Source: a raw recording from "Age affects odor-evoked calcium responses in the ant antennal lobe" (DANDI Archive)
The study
The authors image odour-evoked calcium signals in the antennal lobe of living clonal raider ants (Ooceraea biroi), and ask whether odour coding differs between young, nurse-like ants (about two weeks old) and older, forager-like ants (about two months old). Ants received general odorants, alarm pheromones or paraffin oil solvent; odours were at 3% or 48%.

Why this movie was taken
It is one of many recordings in the collection, not chosen for what it shows. A 15-day-old worker (clonal line B; ie1-DsRed, ObirOrco-QF2, 15xQUAS-GCaMP6s) is given 3% 3-hexanone, a general odorant, triggered from 2.4 to 7.4 s. GCaMP6s reports calcium in Orco-positive olfactory sensory axons in the glomeruli. Right antennal lobe, nominally lateral up and anterior right, but the picture may be rotated or mirrored. Top row: mean of 4 planes 25-70 µm deep; bottom: 4 planes 85-130 µm deep, with separate contrast. Left: fluorescence; right: dF/F against the first 3 volumes (dark grey none, brighter a rise, black a fall). 40 two-photon volumes, 1.21 s apart, 0-47.18 s; 0.385 µm per pixel. Only 8 of 33 planes are used, so some glomeruli are missed. Planes are aligned in x and y only; depth shifts can cause flicker or bright and dark mottling, and bleaching slow dimming.

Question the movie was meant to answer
Does calcium in the sensory axons change around the odour period, and if so where, when and for how long?

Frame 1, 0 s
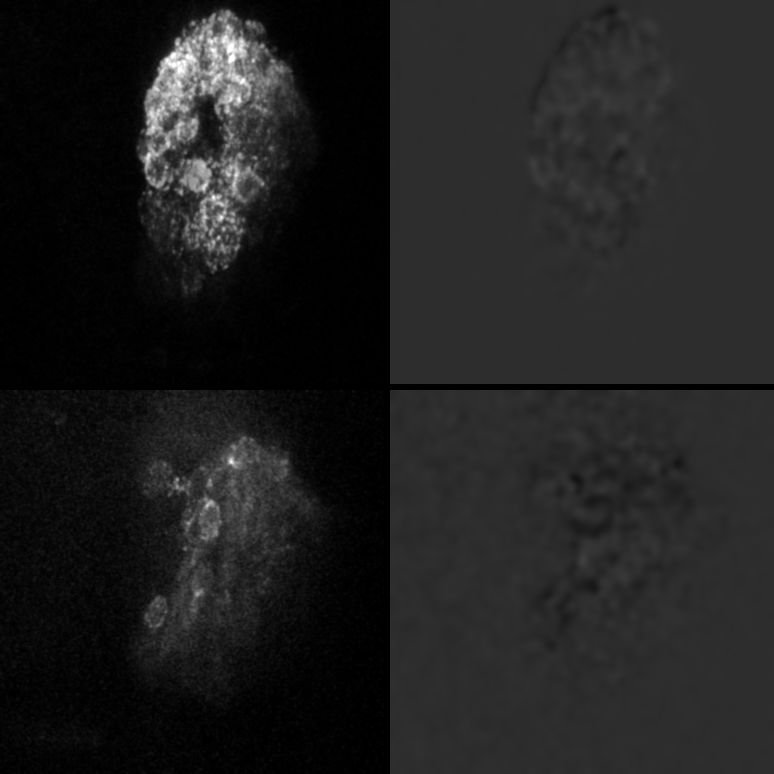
The ant's antennal lobe is at rest, before the odour is triggered. Olfactory sensory neurons in the antenna send axons into this lobe, where, as in other insects, axons carrying the same receptor generally converge on one glomerulus and synapse onto projection and local neurons. When an odorant opens receptor-Orco channels, the neurons fire, calcium enters their terminals through voltage-gated channels, and transmitter is released. GCaMP6s reports that presynaptic calcium, so the experiment asks which glomeruli 3-hexanone recruits and how long their input stays active.

In the shallower planes, Orco-positive terminals fill a crowded cluster of glomeruli around an unlabelled core, which probably holds neurites of other neurons or tracts. Several glomeruli appear as bright rims with dimmer centres, suggesting that sensory terminals concentrate in an outer shell. Deeper, a few separate ring-like glomeruli stand out beside faint streaks that may be axon bundles. Resting brightness mixes indicator level, axon density and basal calcium, so a bright glomerulus is not necessarily an active one.

No glomerulus shows a distinct calcium rise in either depth range. The weak mottling in the deep dF/F, including a dark arc near one ring, fits slight movement or noise, and this volume is itself part of the baseline.

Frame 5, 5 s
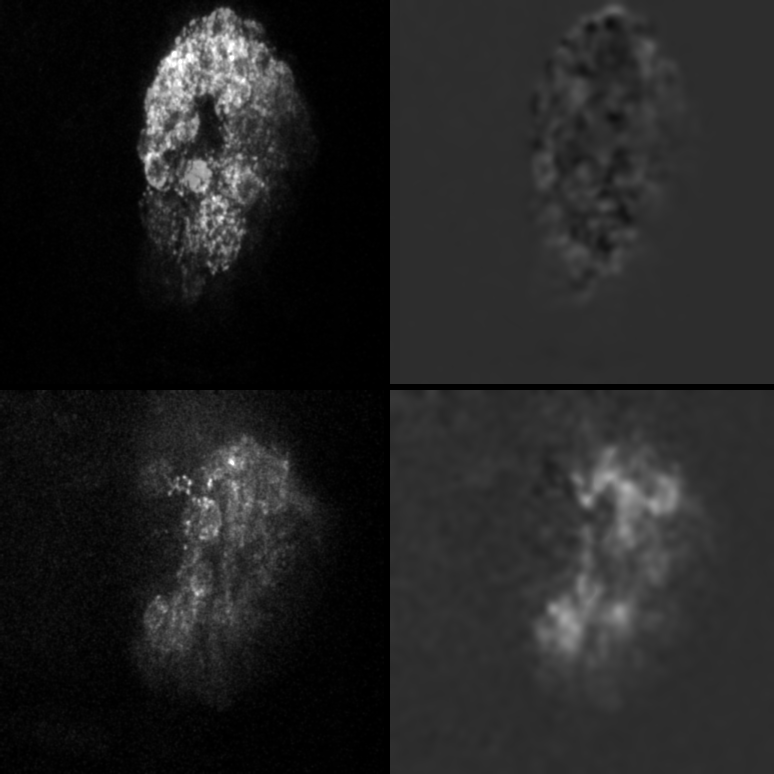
The antennal lobe is probably receiving its first odour-driven input. Deep Orco-positive terminals brighten abruptly at about 5 s, roughly 2.5 s after the trigger, by about 45-65% in regions at opposite ends of the deep lobe, with a weaker band between them. The likeliest cause is 3-hexanone opening receptor-Orco channels on several sets of sensory neurons, whose spikes admit calcium to their terminals; odour travel to the antenna could account for much of the delay. In a second 3-hexanone trial from this ant the same ends start to rise in the same volume, whereas propionic acid raises neither.

Movement explains this less well. The ring-like deep glomeruli keep their outlines, and the shallower glomeruli still match their resting texture as closely as before the odour, so the tissue has hardly shifted. Shallow changes are small and mixed, though one little glomerulus beside the unlabelled core and dim terminals at one end begin to gain. A slight depth change confined to the deep planes is not excluded. If the axons are firing, the same regions should climb further while the odour lasts.

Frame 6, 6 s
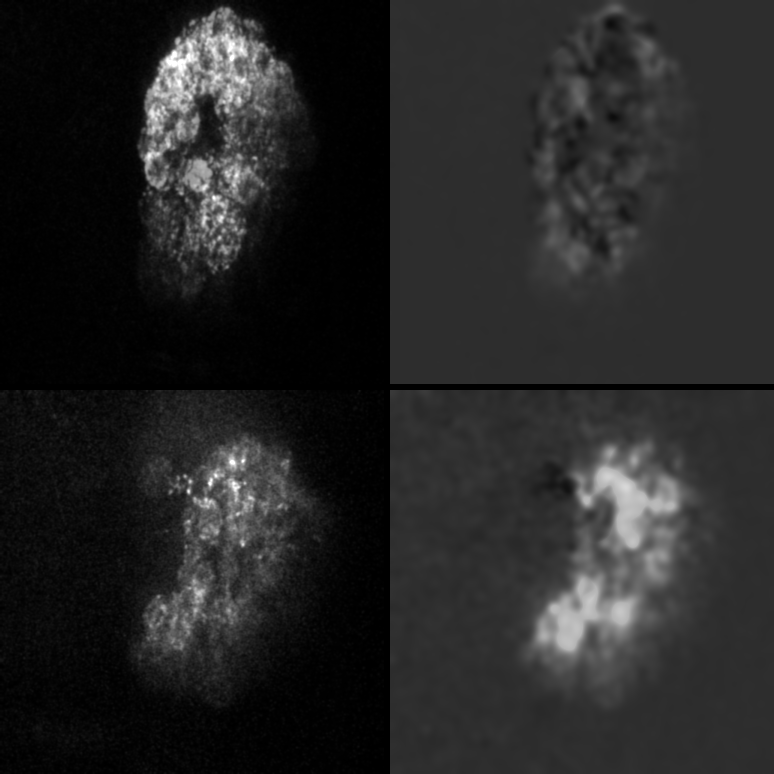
Calcium is building in the deep sensory terminals while the odour is still on. Both deep regions that began to brighten at 5 s roughly double their rise to about 95-100% without moving, and a smaller patch beside one of them climbs faster still, to about 140%. A deepening signal in fixed places is what continued firing of certain Orco-positive axons would give, as presynaptic calcium accumulates and GCaMP6s follows it slowly. New bright puncta appear among the axon-like streaks, probably terminals that were dim at rest and are now filled with calcium. One ring-like glomerulus is still outlined but gains only about 20%, so the input is selective.

A first shallow recruitment also shows through the mottling: the little glomerulus beside the unlabelled core is up by about 30%, and dim terminals at one end by about 65%. The shallower texture still fits its resting position, so a depth shift is an unlikely source of most of this. A faint loss around the separate deep glomerulus could be slight local movement or a small fall in its resting calcium.

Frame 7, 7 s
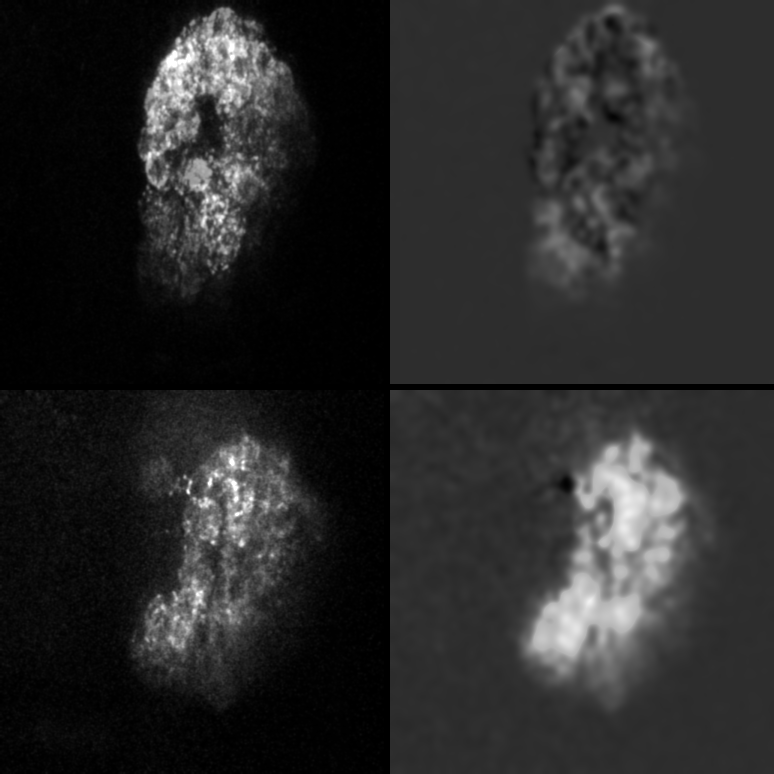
Deep in the antennal lobe, calcium keeps building and spreading in Orco-positive terminals as the odour period closes. Both original regions reach about 150-170% above rest in place, and the band between them, weaker until now, climbs to about 135%. More axon groups crossing threshold, or weaker inputs summing slowly in GCaMP6s, could produce this spread. The ring-like glomerulus beside the main peak is still visible and gains only about 40%, so neighbouring axon groups differ strongly in their drive.

Some local movement has joined in. In the small cluster of bright terminals beside the lobe, those on the outer side fade while those facing the lobe stay bright, leaving a compact loss there. The shallower glomeruli, however, still match their resting texture almost as well as before the odour, so a shift of the whole lobe cannot account for the deep rise. Their mottling is joined by a clear gain at the end nearest one deep region, where dim terminals have about doubled in brightness, and the little glomerulus beside the core stays about 30% up. Weak shallow recruitment is therefore likely.

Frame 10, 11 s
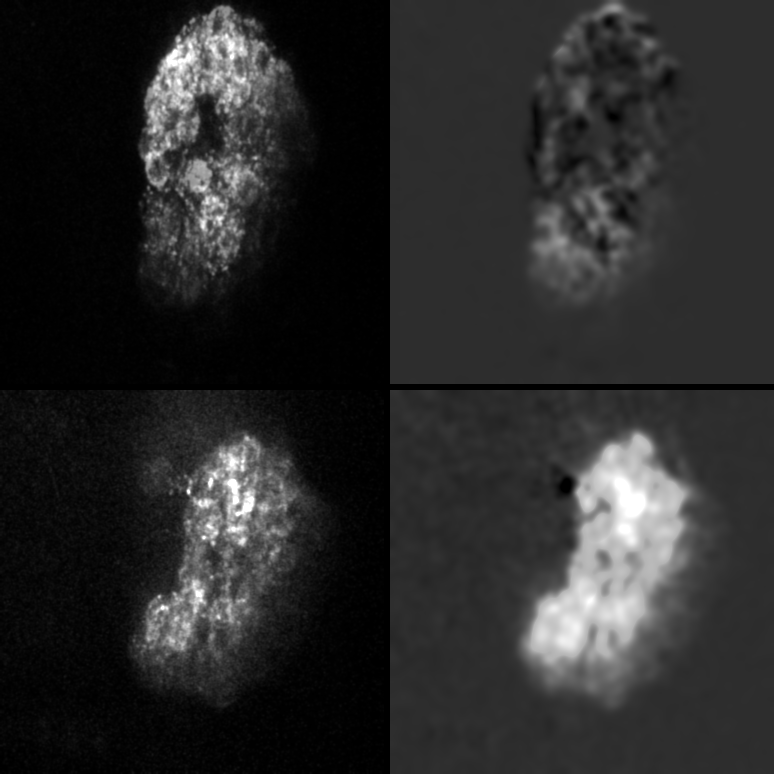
The deep response reaches its peak soon after the odour valve should have closed, and its growth slows just then. During the odour the lobe-wide rise gained about 20 percentage points per volume; it gains about 7 by 8 s, fewer by 10 s and almost none by 11 s, when the strongest regions stand more than 200% above rest. Sensory axons whose stimulus is fading would behave like this, with residual vapour and slow GCaMP6s carrying the signal a few seconds past 7.4 s. The other 3-hexanone trial from this ant peaks at the same time with a similar pattern.

The brain does move in this interval. The shallower glomeruli become strongly mottled at 8-10 s and partly settle by 11 s, and the compact loss beside the lobe deepens. Displacement may therefore add to the signal, but most of the deep rise was in place before the shallower lobe lost its match. A curved string of terminals that was bright at 7 s has thickened into clumps at the peak, probably as those terminals brighten further.

Among shallower terminals, the gain at one end widens and the little glomerulus beside the core stays raised, both probably weak recruitment.

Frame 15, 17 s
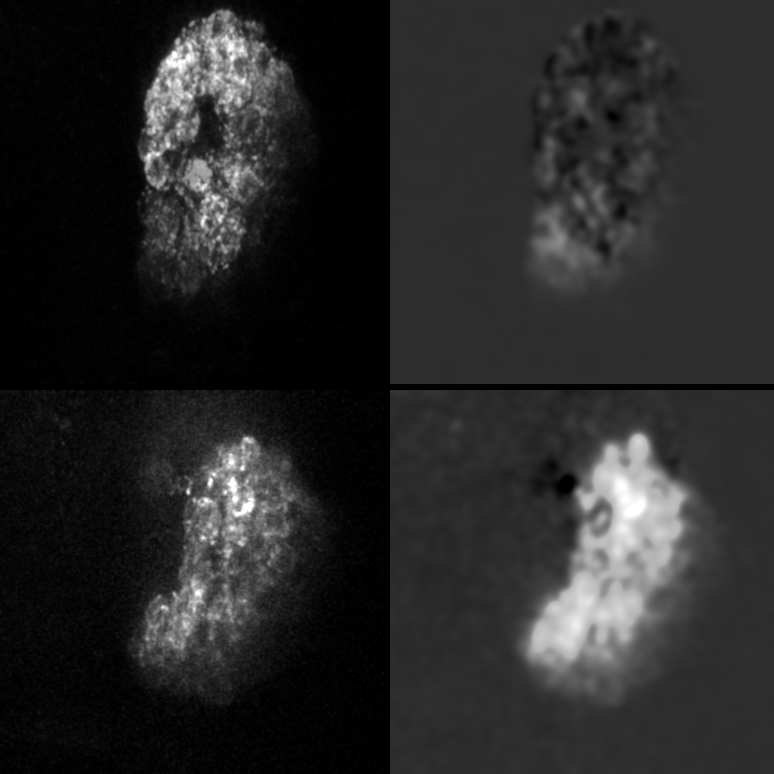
The deep sensory terminals stay strongly raised almost 10 s after the odour period, easing only slightly. The lobe-wide rise falls by about a tenth from its peak, and the two strongest regions still stand about 180-200% above rest. Such slow clearance is unusual but not impossible: in fruit flies, sensory axons in about a quarter of glomeruli kept a prolonged calcium response more than 5 s after odour offset, though most returned to baseline within 20 s (PMC5960692). Lingering 3-hexanone, sustained firing or slow calcium removal could each hold it up.

A lasting whole-lobe displacement fits poorly, because the shallower glomeruli have settled back close to their resting texture while the deep plateau hardly changes. Beside the main peak, a ring of weak gain around a brighter centre becomes clearer. It marks the ring-like glomerulus that was already bright at rest; it is still outlined and gains far less than its neighbours. The loss beside the lobe persists with a widening faint halo, so some local displacement or dimming remains.

With the mottling reduced, shallow recruitment is easier to see: the little glomerulus beside the core remains about 30% up, and the terminals at one end stay bright.

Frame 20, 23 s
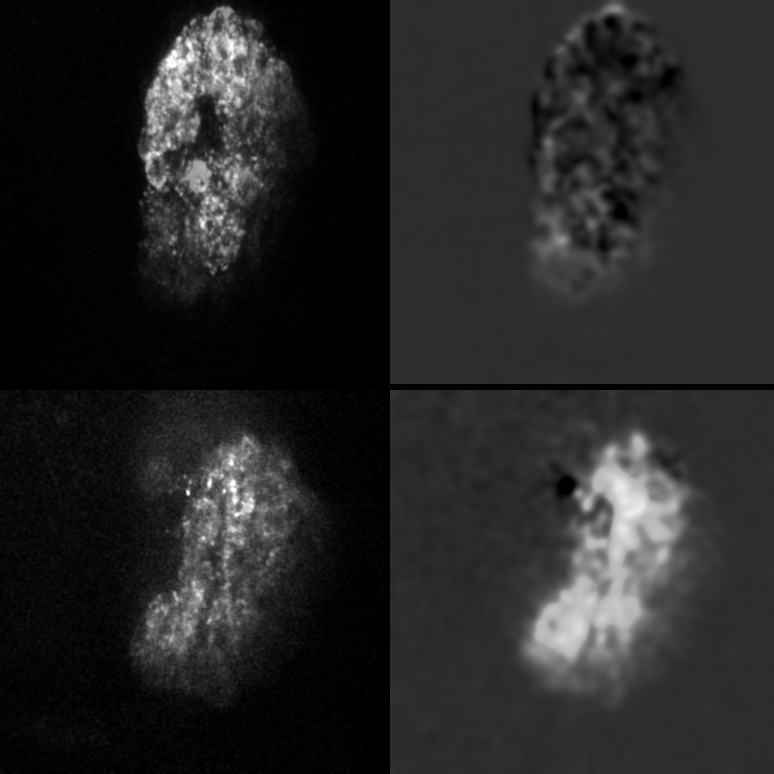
The deep sensory terminals are starting to clear their calcium. The lobe-wide rise falls by roughly a sixth between 18 s and 23 s, mostly after 19 s, and the fall is uneven: weak gaps widen through the middle of the lobe and ring-shaped dips emerge near its outer edge, while a strip through the main peak and the opposite region stay high. Groups of axons with weaker drive probably drop toward rest first, which exposes ring-like glomeruli that gained little. Axon-like streaks also stand out more as the terminals around them dim. The other 3-hexanone trial from this ant declines over the same seconds, somewhat faster.

A drift back toward the starting depth is not supported, since the deep texture does not become more like its resting state and the loss beside the lobe persists. The lobe does jolt at 23 s, when shallow mottling deepens abruptly and a new bright edge appears at the far end, so movement may add to the last step of the decline.

The shallow gain at one end shrinks slowly, as a decaying weak response would.

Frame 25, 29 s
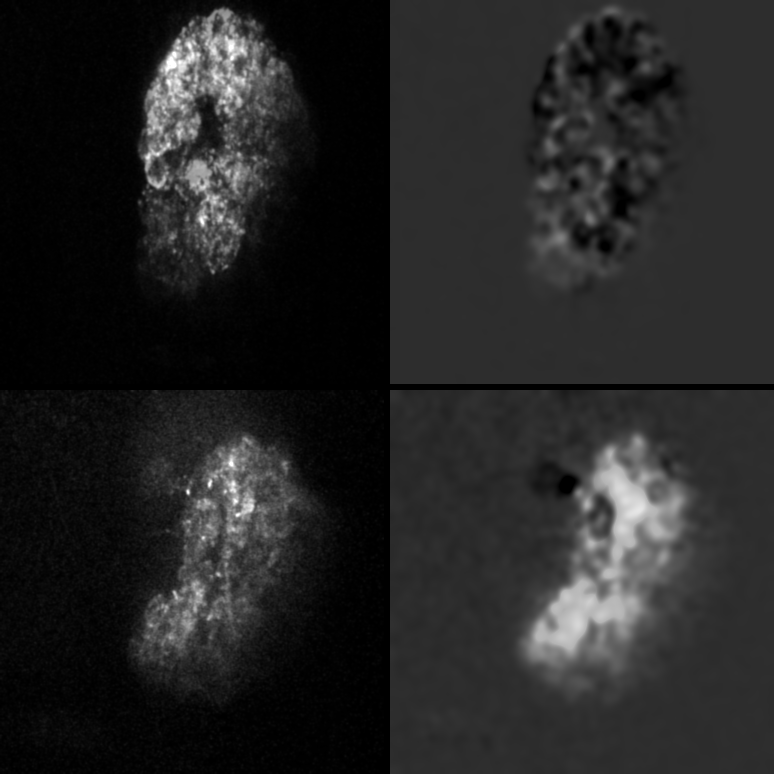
The deep sensory terminals continue their slow clearance while the lobe around them moves. Both strongest regions ease but still stand roughly 120-130% above rest at 29 s, and the gap beside the main peak deepens as its ring-like glomerulus sinks close to its resting level. The loss beside the lobe spreads at 27 s over the separate glomerulus, which could be local displacement, bleaching or a fall in its resting calcium.

A natural test comes at 28 s, when the shallower glomeruli lose most of their mottling for one volume and match their resting texture closely, then become mottled again. The deep signal passes through this return with no more than its steady decline. A shift of the whole lobe should have affected both depths, so most of the deep rise is probably calcium that has lasted more than 20 s after the odour, although separate deformation of the deep tissue remains possible.

The same quiet volume shows shallow recruitment plainly: with little displacement to confuse it, the small glomerulus beside the unlabelled core stands about 30% up and the terminals at one end remain raised, against a mild broad loss elsewhere.

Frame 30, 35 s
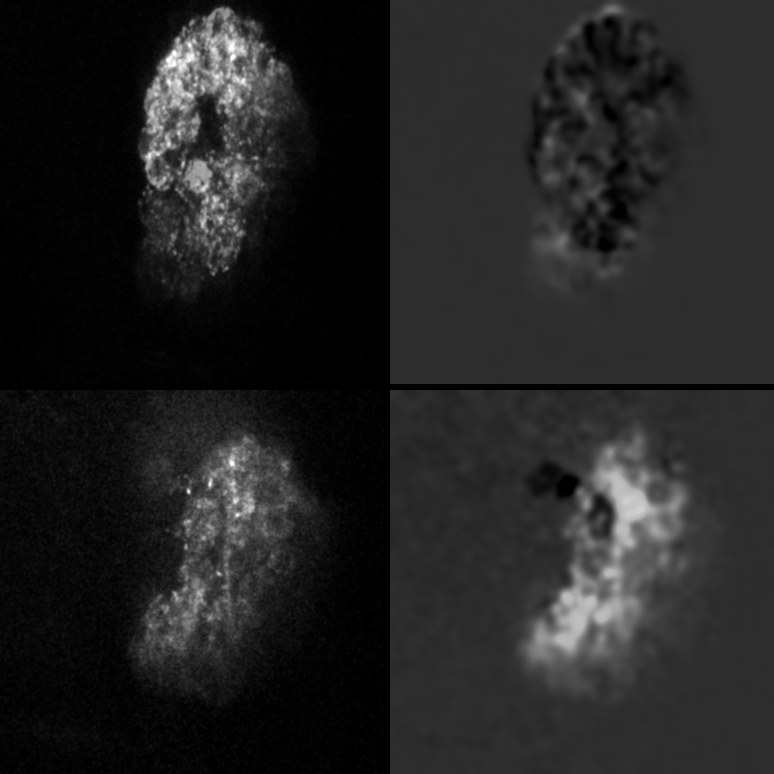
The deep sensory terminals keep losing signal slowly, mostly without changing their anatomy. The end opposite the main peak thins and breaks into patches, the strip through the peak narrows slightly, and the gap beside it darkens. The axon-like streaks and bright terminals stay largely in place while dimming, and both strong regions lose about a quarter of their rise over 6 s. Calcium clearing from Orco-positive terminals fits this best. Bleaching would look similar but is too small to explain it, since the shallower lobe as a whole has lost only about 5% since the start.

A signal still raised almost 28 s after the odour period is long for sensory firing alone. In the other 3-hexanone trial from this ant, the deep rise has mostly gone by this time, so here a lasting local displacement may support part of what is left.

Small movements continue. Shallow mottling weakens, returns at 33 s and eases again, yet the small glomerulus beside the core stays up in the quieter volumes. The halo over the separate deep glomerulus shrinks and re-expands; the gap beside the main peak now falls below its resting level, where the ring-like glomerulus was bright at rest.

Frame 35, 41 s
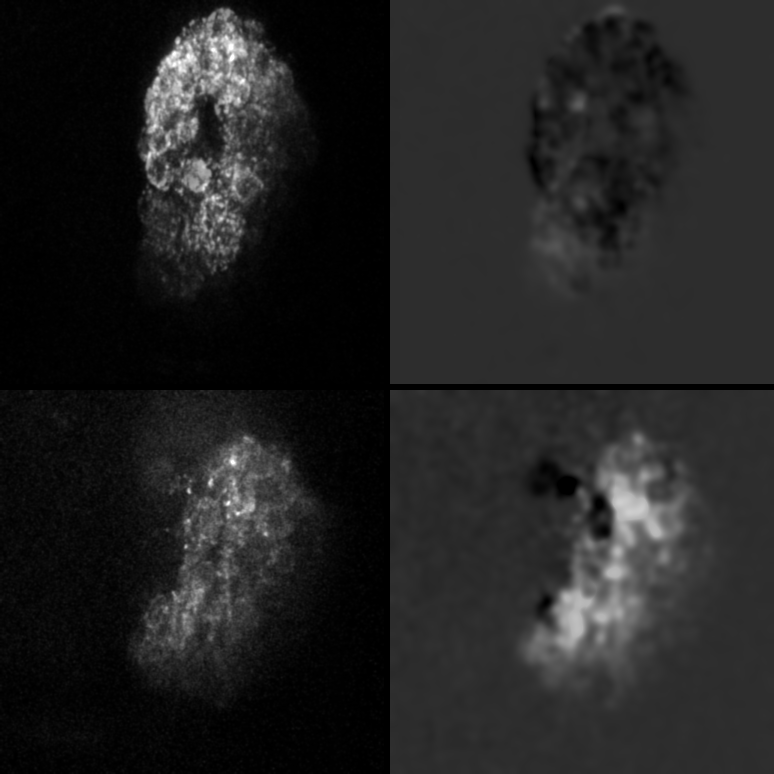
The deep terminals keep fading slowly, and two ring-like glomeruli now show as losses within them. At the edge of the region opposite the main peak, a small loss appears faintly by 36 s and becomes distinct by 40 s, while the gap beside the peak darkens. Both lie where a glomerulus with a bright, terminal-rich rim stood at rest. The surrounding calcium rise had probably been covering rims that dimmed through bleaching or earlier local displacement, so fading exposes them. Such losses do not argue against calcium in the neighbours: with propionic acid, the same ring-like glomeruli dim in this ant although nothing around them rises.

The shallower glomeruli become strongly mottled at 38 s, then settle by 41 s, when several show crisp rims again, as at rest. Most now carry a mild, broad loss, probably bleaching plus some misalignment, but the small glomerulus beside the core is still over 20% up and the terminals at one end remain raised. The deep signal declines smoothly through both the mottled and the settled volumes, so these passing shifts do not make it, though a lasting local displacement could still add to it.

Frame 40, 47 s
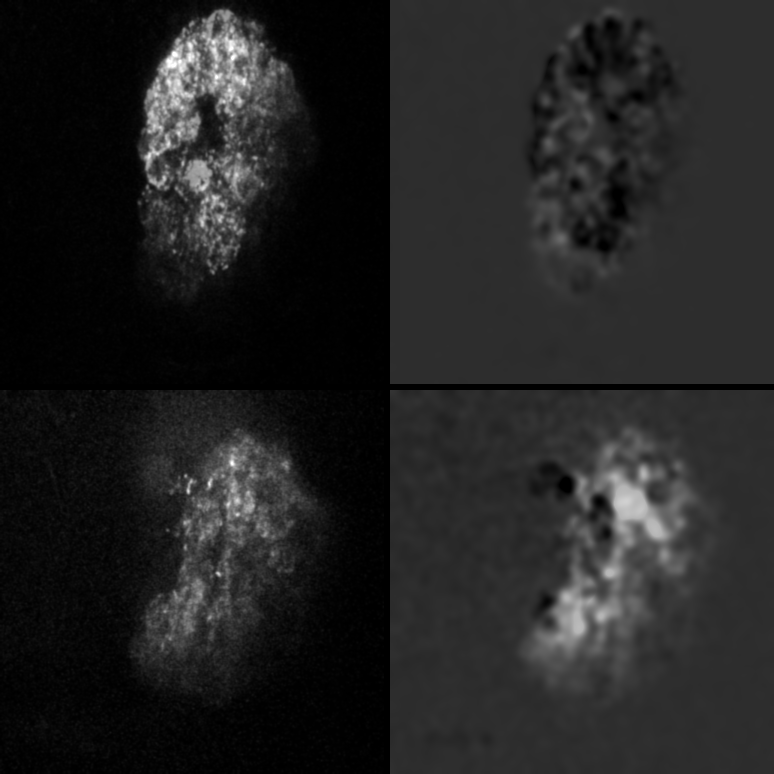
The antennal lobe shifts once more as the recording ends, but its remaining deep signal barely follows. The shallow glomeruli are quiet at 42 s, darken at 44 s and become strongly mottled by 45-46 s, while one loses its crisp terminal-rich rim. Deep, bright terminals beside the lobe, faded since the odour period, return at 44-45 s, so tissue there has moved partway back. The region opposite the main peak thins slightly and the weaker band goes on fading.

The strip through the main peak hardly changes and still stands about 85% above rest almost 40 s after the odour period. In the other 3-hexanone trial from this ant, the same region had returned to baseline by now, and the deep texture had come closer to its resting state than it does here. Part of this remnant is therefore probably lasting displacement rather than calcium, although slower clearance in this trial is possible.

Before the last shift, at 42 s, the small shallow glomerulus beside the core is still about 30% up; as mottling grows its rise halves, which movement alone could cause.

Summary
Olfactory sensory axons carry odour signals from the ant's antenna into antennal lobe glomeruli, where firing admits calcium and triggers transmitter release; GCaMP6s reports that presynaptic calcium. At 0 s the lobe was at rest, with a crowded shallow cluster and a few ring-like deep glomeruli. At about 5 s, during the odour, deep terminals brightened abruptly at opposite ends of the lobe. The rise spread by 7 s, stopped growing by 10-11 s, a few seconds after the valve closed, and stayed near its peak to about 18 s. It then declined slowly and unevenly to half its peak by about 35 s, but a strip stayed raised at 47 s.

Ring-like deep glomeruli gained less than their neighbours and later dipped below rest as the surrounding rise faded. The lobe also moved, most clearly at 8-10, 23-27, 33, 38 and 45-46 s, but the deep rise began before these shifts and hardly followed them. Odour-evoked calcium probably dominates, with some local displacement added.

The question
Yes, most probably. Calcium rises during the odour period in deep Orco-positive terminals, starting at about 5 s, strongest in two regions at opposite ends, with peak gains above 200%. A second 3-hexanone trial from this ant repeats the onset, the regions and the peak time, then returns to baseline by about 40 s. With propionic acid the shallow lobe shifts at least as much, yet the deep lobe does not rise. The end of the response cannot be dated here, because the remnant after about 35 s may be partly displacement. Shallow recruitment is weaker but present: a small glomerulus beside the unlabelled core gains about 30% from 6 s and is still raised at 42 s, and dim terminals at one end more than double; both recur in the repeat. Unsampled planes could hold other responding glomeruli.

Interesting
1. The deep rise outlasts the odour by tens of seconds. In flies, some sensory axons keep a prolonged calcium response after odour offset, but most reach baseline within 20 s (PMC5960692). Lingering vapour, sustained firing or slow calcium removal could prolong it here. Confidence is high that it outlasts the odour, low on why. Measuring vapour at the antenna and recording sensillum spikes would distinguish these.

2. This trial keeps a strip raised at 47 s, whereas the repeat recovers. The deep texture also stays less like its resting state here, and bright terminals beside the lobe fade from 7 s and partly return at 45 s, so local displacement probably props up the remnant; slower calcium clearance is the alternative. Confidence is moderate. Three-dimensional registration of all 33 planes, with a calcium-independent label, would help.

3. One compact shallow glomerulus looks evenly filled and keeps its outline, whereas many neighbours have bright rims. Its axons may fill the core as well as the shell, or express more GCaMP6s; its flat brightness, steady throughout, also suggests detector saturation, which would hide a response. Confidence is low. Lower laser power and synaptic staining would distinguish these.

